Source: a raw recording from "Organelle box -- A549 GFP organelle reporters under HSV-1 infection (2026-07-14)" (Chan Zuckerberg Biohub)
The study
Live A549 human lung adenocarcinoma cells, each well carrying one GFP-tagged organelle marker, were left uninfected or infected with mCherry-tagged herpes simplex virus 1 (HSV-1) at MOI 3 and imaged on a spinning-disk confocal every 3 h.

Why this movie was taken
It is one of 32 infected fields (wells C4, D4) filmed with this marker; 18 uninfected fields (A4, B4) are the controls. The collection follows organelles during infection; this field was not chosen for what it shows. Four panels of one field: top left, GFP-tagged MAP1LC3B (autophagosome marker), a maximum projection that may not span the whole cell depth; top right, label-free phase, one plane; bottom left, the virus's mCherry, which fills infected cells, one plane; bottom right, Hoechst (DNA), one plane. Seven frames at 0, 3, 6, 9, 12, 15 and 18 h after virus was added; 0.351 µm per pixel. Fluorescence is shown at gamma 0.7 with fixed contrast, and the brightest parts can saturate. Bleaching, drift and focus are uncorrected. Cells can move, divide or detach unseen between frames.

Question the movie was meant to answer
Do the MAP1LC3B signal, cell shape, nuclei and viral mCherry change over 18 h after virus is added, and if so when and in which cells?

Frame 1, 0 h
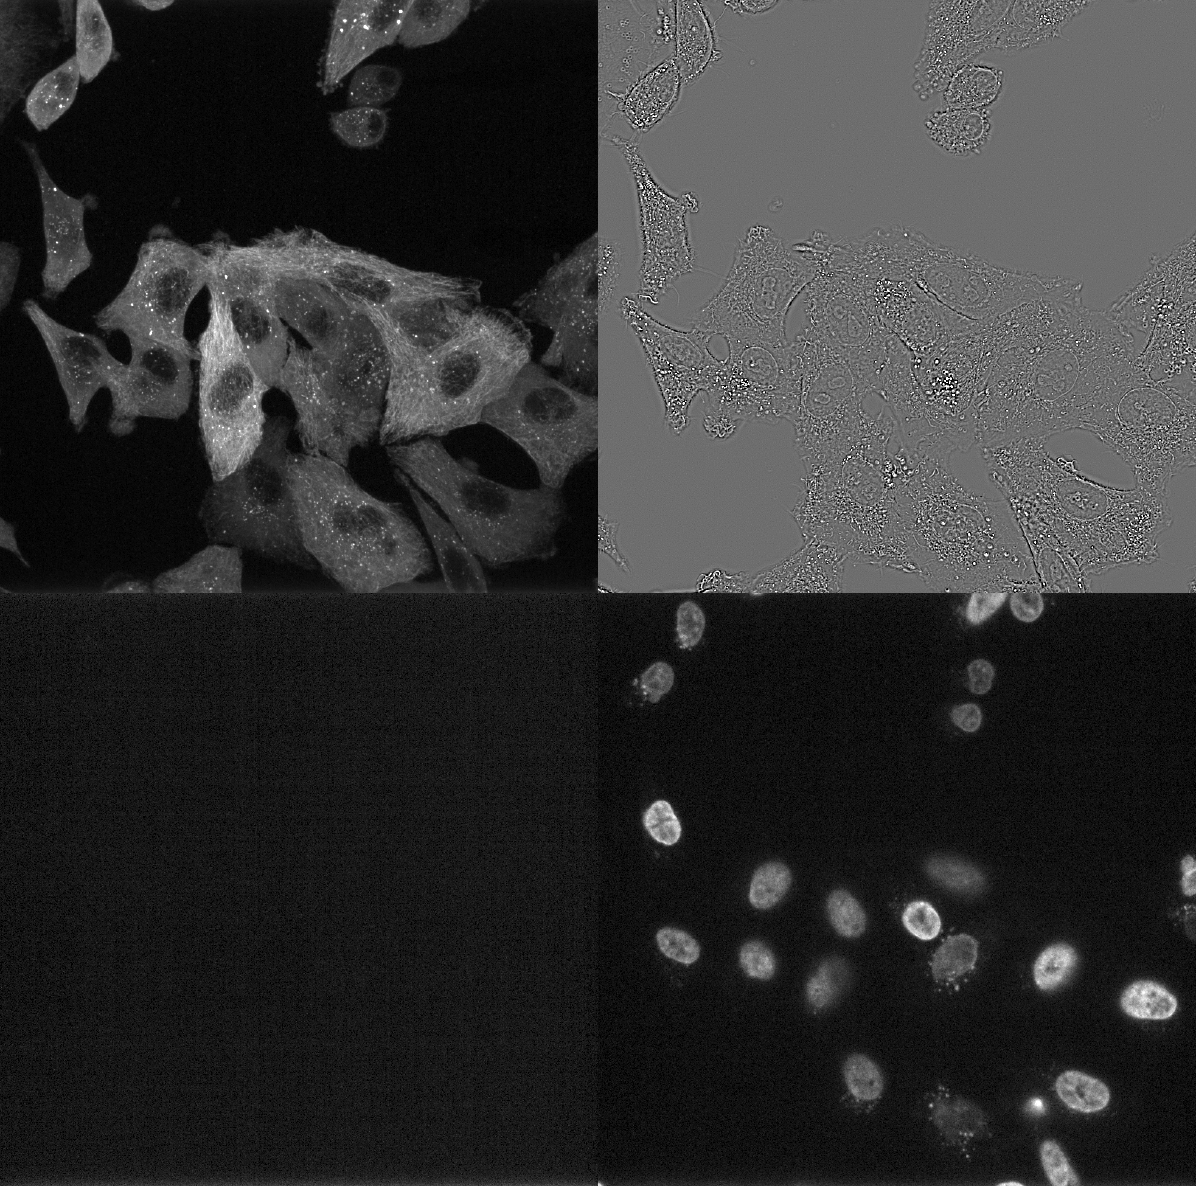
These A549 lung epithelial cells carry GFP-tagged LC3B, which normally exists in two pools: a soluble form in the cytosol, and a lipid-linked form anchored to autophagosome membranes, where it appears as puncta. Autophagosomes deliver cargo to lysosomes, so puncta report a balance between formation and clearance, not flux by itself. HSV-1 enters, sends its genome into the nucleus and takes over transcription there. In other cells its ICP34.5 protein binds Beclin 1 and restrains autophagy, while infection stress can promote LC3 lipidation. The experiment asks which effect shows here, with mCherry marking cells in which viral expression is under way.

At 0 h the cells look uninfected: no mCherry rises above background, as expected before viral genes have been expressed. Most cells are flat, spread and in contact, with a few small, rounder ones nearby. LC3B is mostly diffuse and weaker in the nuclei, with scattered puncta that suggest basal autophagy. The brightest cells also show fine fibres, probably LC3B along microtubules, which it is known to bind. Reporter level varies widely from cell to cell, so each cell is its own best baseline. Hoechst shows smooth oval nuclei; specks outside a few are probably dye in lysosomes.

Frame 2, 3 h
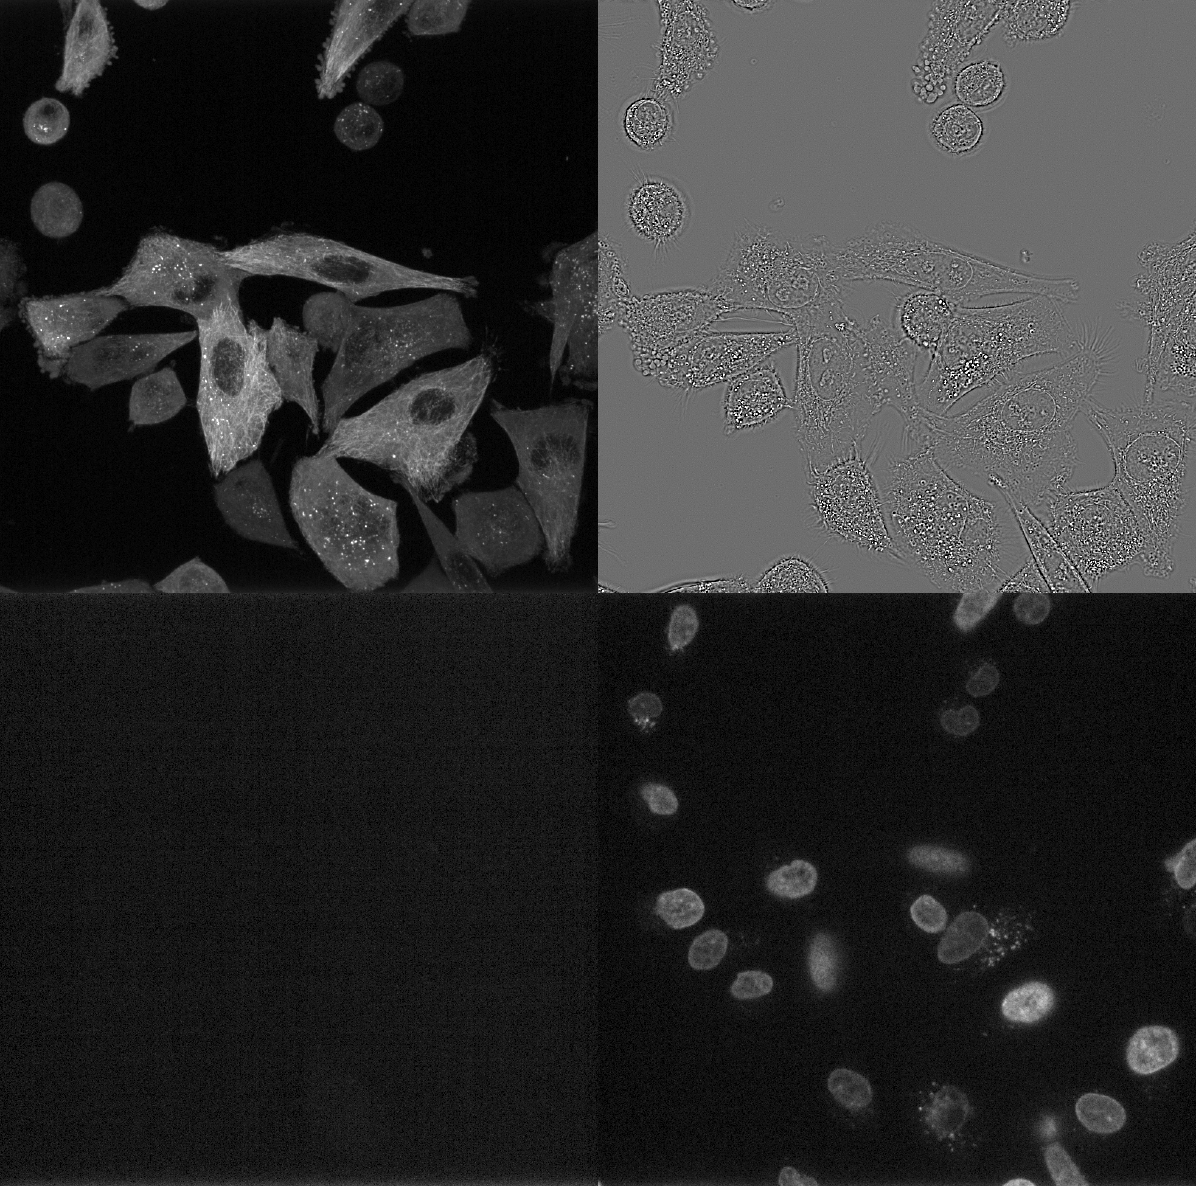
The cells are pulling in their edges and loosening contact while viral mCherry is still essentially absent: only the broad cell at the lower edge of the group shows a trace just above background, the first sign of viral expression. The continuous island has opened into separate, narrower cells with wide gaps, and several outlying cells, including one that was long and spread, have become round, some fringed by what are probably retraction fibres. The area covered by cells falls by about 15%, whereas it grew by 9–18% over the same 3 h in three uninfected fields, so ordinary motility is an unlikely cause and this is probably an early cytopathic effect, although handling may differ between wells. Nuclei remain compact and interphase-like, without condensed chromosomes, which argues against mitotic rounding. HSV-1 immediate-early proteins are typically made by 3 h, and infection is known to weaken adhesion and remodel actin. Missing mCherry does not rule out infection, because the reporter must accumulate and mature.

LC3B shows no uniform response: puncta are larger and brighter in the broad cell, but fewer in the cell that rounded. Fibrous LC3B persists in the brightest cells, suggesting their microtubules are largely intact.

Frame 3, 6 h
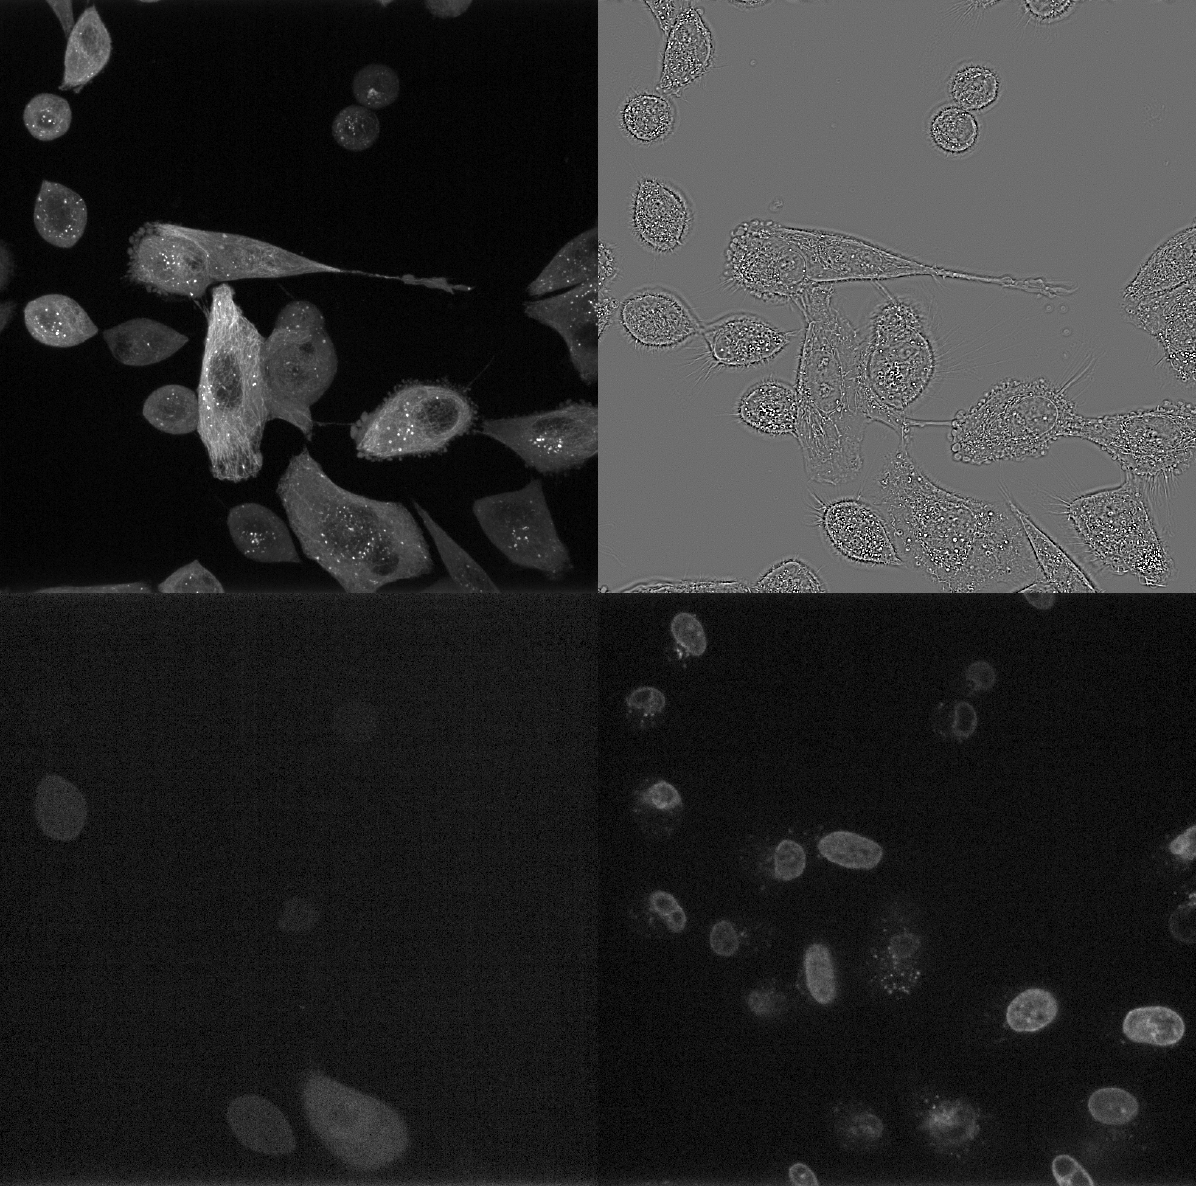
Viral expression is now clear in a minority of cells. mCherry is strongest in the broad cell that already showed a trace, its smaller neighbour and the outlying cell that had rounded; two other rounded cells are barely above background. The broad cell remains flat, while the outlying cell stays rounded and regains only a slight point, so mCherry and rounding are not tightly coupled.

Retraction meanwhile spreads through mCherry-negative cells, and the cell-covered area has fallen to about 60% of its starting value: one large cell contracts into an oval ringed with blebs, probably from actomyosin contraction, and the elongated upper cell leaves a thin tail. Several nuclei now have a bright Hoechst rim and dark interior, some in mCherry-negative cells. This fits replication compartments pushing chromatin outward, with the reporter lagging, although a single focal plane could exaggerate it.

LC3B puncta become brighter and cluster near nuclei in several cells with and without mCherry, meaning more autophagosomes form or fewer are cleared. The broad positive cell runs the other way, its puncta and diffuse LC3B both starting to dim. Fibrous LC3B persists in the tall central cell.

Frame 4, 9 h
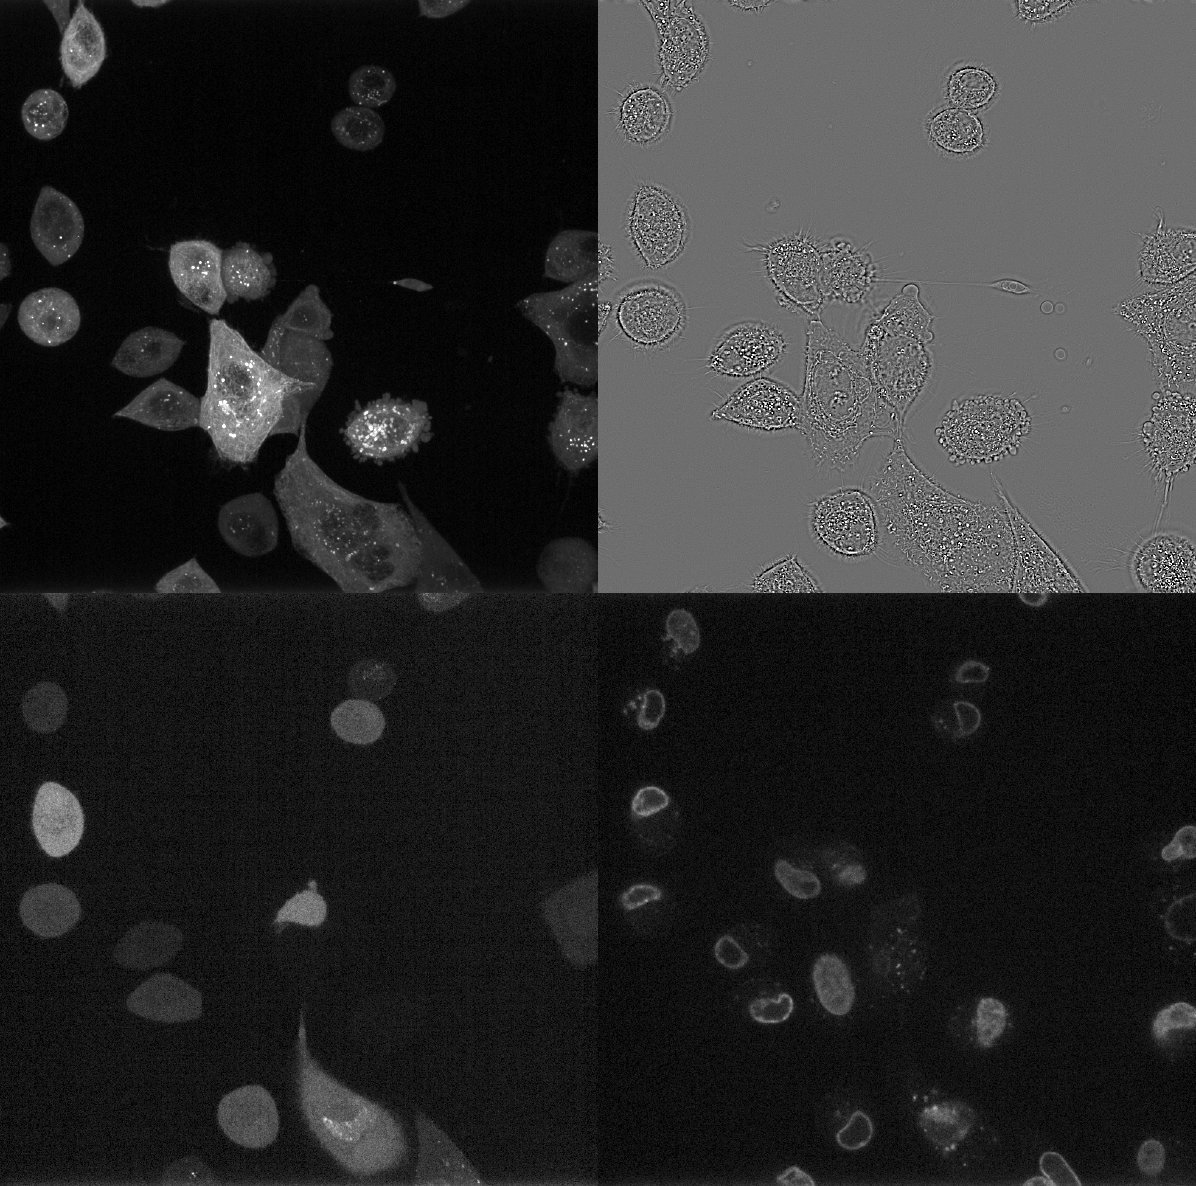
Viral expression now spreads through about half of the cell-covered area, and LC3B behaves differently in cells with strong and with little or no mCherry. The outlying cell and the small cell beside the tall central cell are brightest. Two left-hand cells whose nuclei already had bright Hoechst rims at 6 h are now mCherry-positive, supporting the idea that the reporter lags behind nuclear infection. Many positive cells now have thin chromatin rims or crescents, as expected when replication compartments enlarge.

LC3B puncta grow most where viral expression is late: the blebbing oval cell, with only a trace of mCherry, fills with large puncta, and the tall central cell, mCherry-negative with a smooth oval nucleus, gains bright perinuclear ones. The broad positive cell and its smaller neighbour instead have dimmer puncta, and their diffuse LC3B dims too, so loss of the reporter through host shutoff may contribute alongside viral restraint of autophagy.

In the broad cell, mCherry specks appear in a Hoechst-poor zone within or against the nuclear outline. They do not match LC3B puncta or the cell's Hoechst specks, so nuclear viral assembly is as plausible as lysosomal capture.

The elongated upper cell rounds up, leaving an LC3B-containing fragment on a thin tether.

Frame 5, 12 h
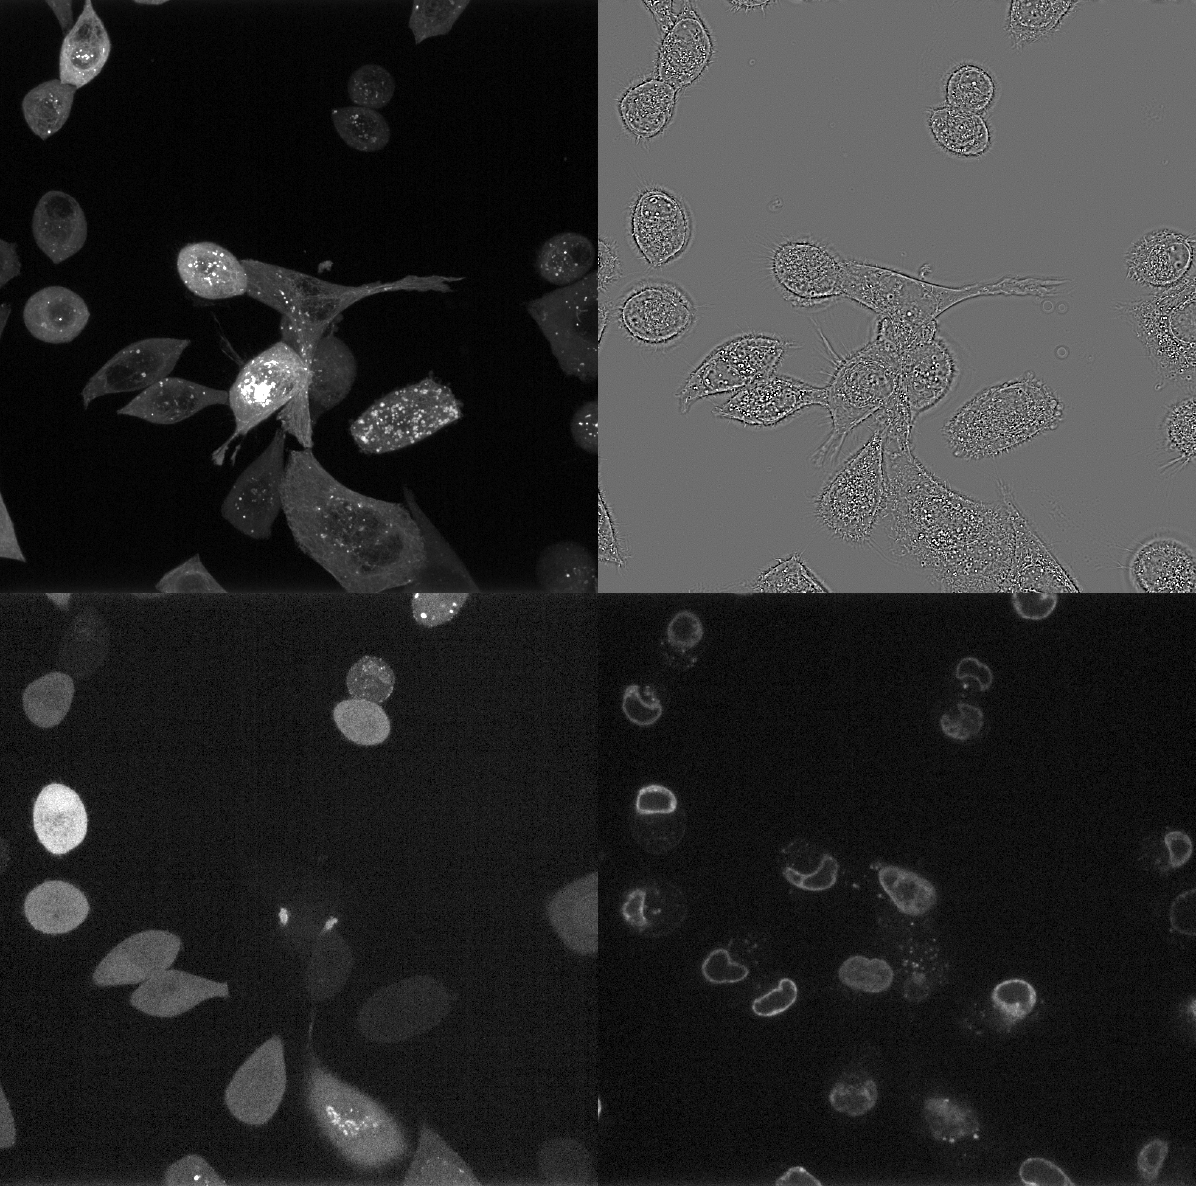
Infection now becomes evident in cells with little or no mCherry at 9 h. The blebbing oval cell rises from a trace to faintly positive as its chromatin forms a bright rim, and the pale cell beside the tall central one also becomes positive. The bright LC3B cell above them gains a chromatin rim while still lacking detectable mCherry, again showing the reporter lagging.

LC3B accumulation therefore probably marks an earlier or slower stage in some cells. The tall central cell contracts onto retraction fibres, its puncta merging into a dense perinuclear cluster although its nucleus stays largely smooth and mCherry near background. The oval cell loses most blebs and its puncta disperse without losing overall signal. Several strongly positive round cells have fewer puncta, consistent with viral restraint or reporter shutoff.

Rounding is reversible: the upper cell re-spreads along its former tether, probably reabsorbing the fragment, and a round positive cell becomes teardrop-shaped. The upper cell also spreads across the small bright cell, whose outline persists in phase with a faint mCherry haze between two bright edge specks. It has probably been pushed out of the focal plane rather than lysed.

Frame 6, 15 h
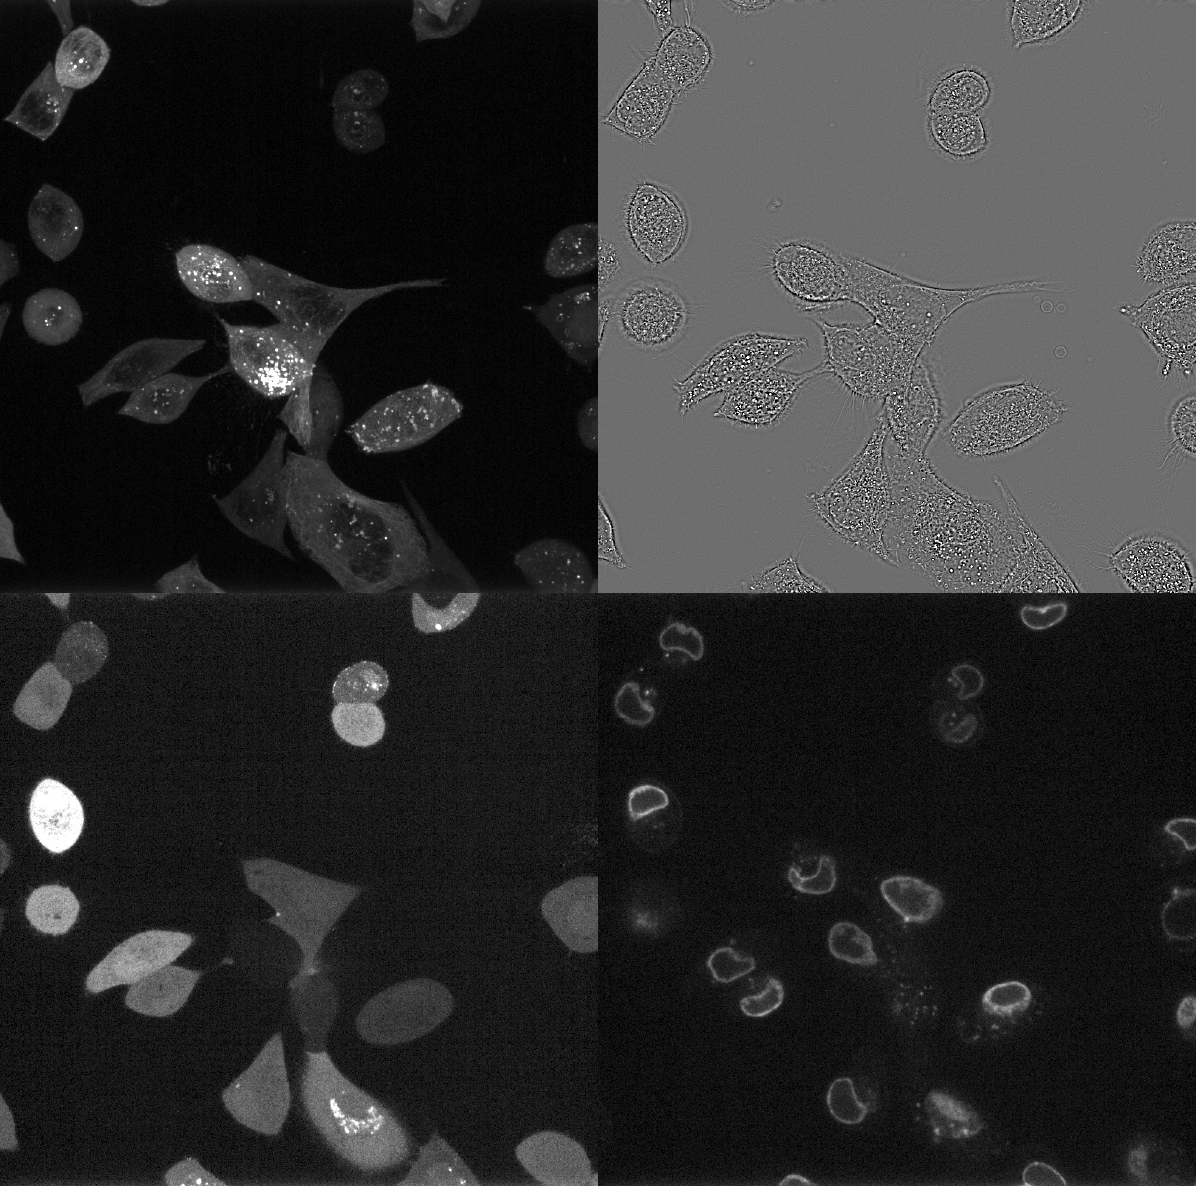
Infection now reaches almost every cell, including the late ones. The re-spread upper cell goes from virtually no mCherry to clear signal as its chromatin gathers into a rim. The tall central cell also gains a notched chromatin rim with barely detectable mCherry, so its earlier LC3B build-up preceded overt signs of infection. The bright LC3B cell beside the upper cell still lacks clear mCherry despite marginated chromatin: reporter expression there is delayed by hours or weak.

LC3B does not follow one course. The central cell's dense cluster loosens into separate large puncta as it re-spreads, probably by vesicle redistribution rather than clearance. The oval cell's puncta become smaller and collect toward its ends as mCherry rises, consistent with viral restraint or turnover. A positive upper-left cell keeps several bright puncta while re-spreading, although their combined signal does not rise; viral expression therefore reduces puncta without abolishing them.

The teardrop cell also flattens, showing that adhesion remains dynamic even with its chromatin pushed aside. The broad cell's mCherry specks brighten in the Hoechst-poor zone within or against its nucleus, still apart from LC3B puncta, which favours viral assembly there over autophagic capture without proving it.

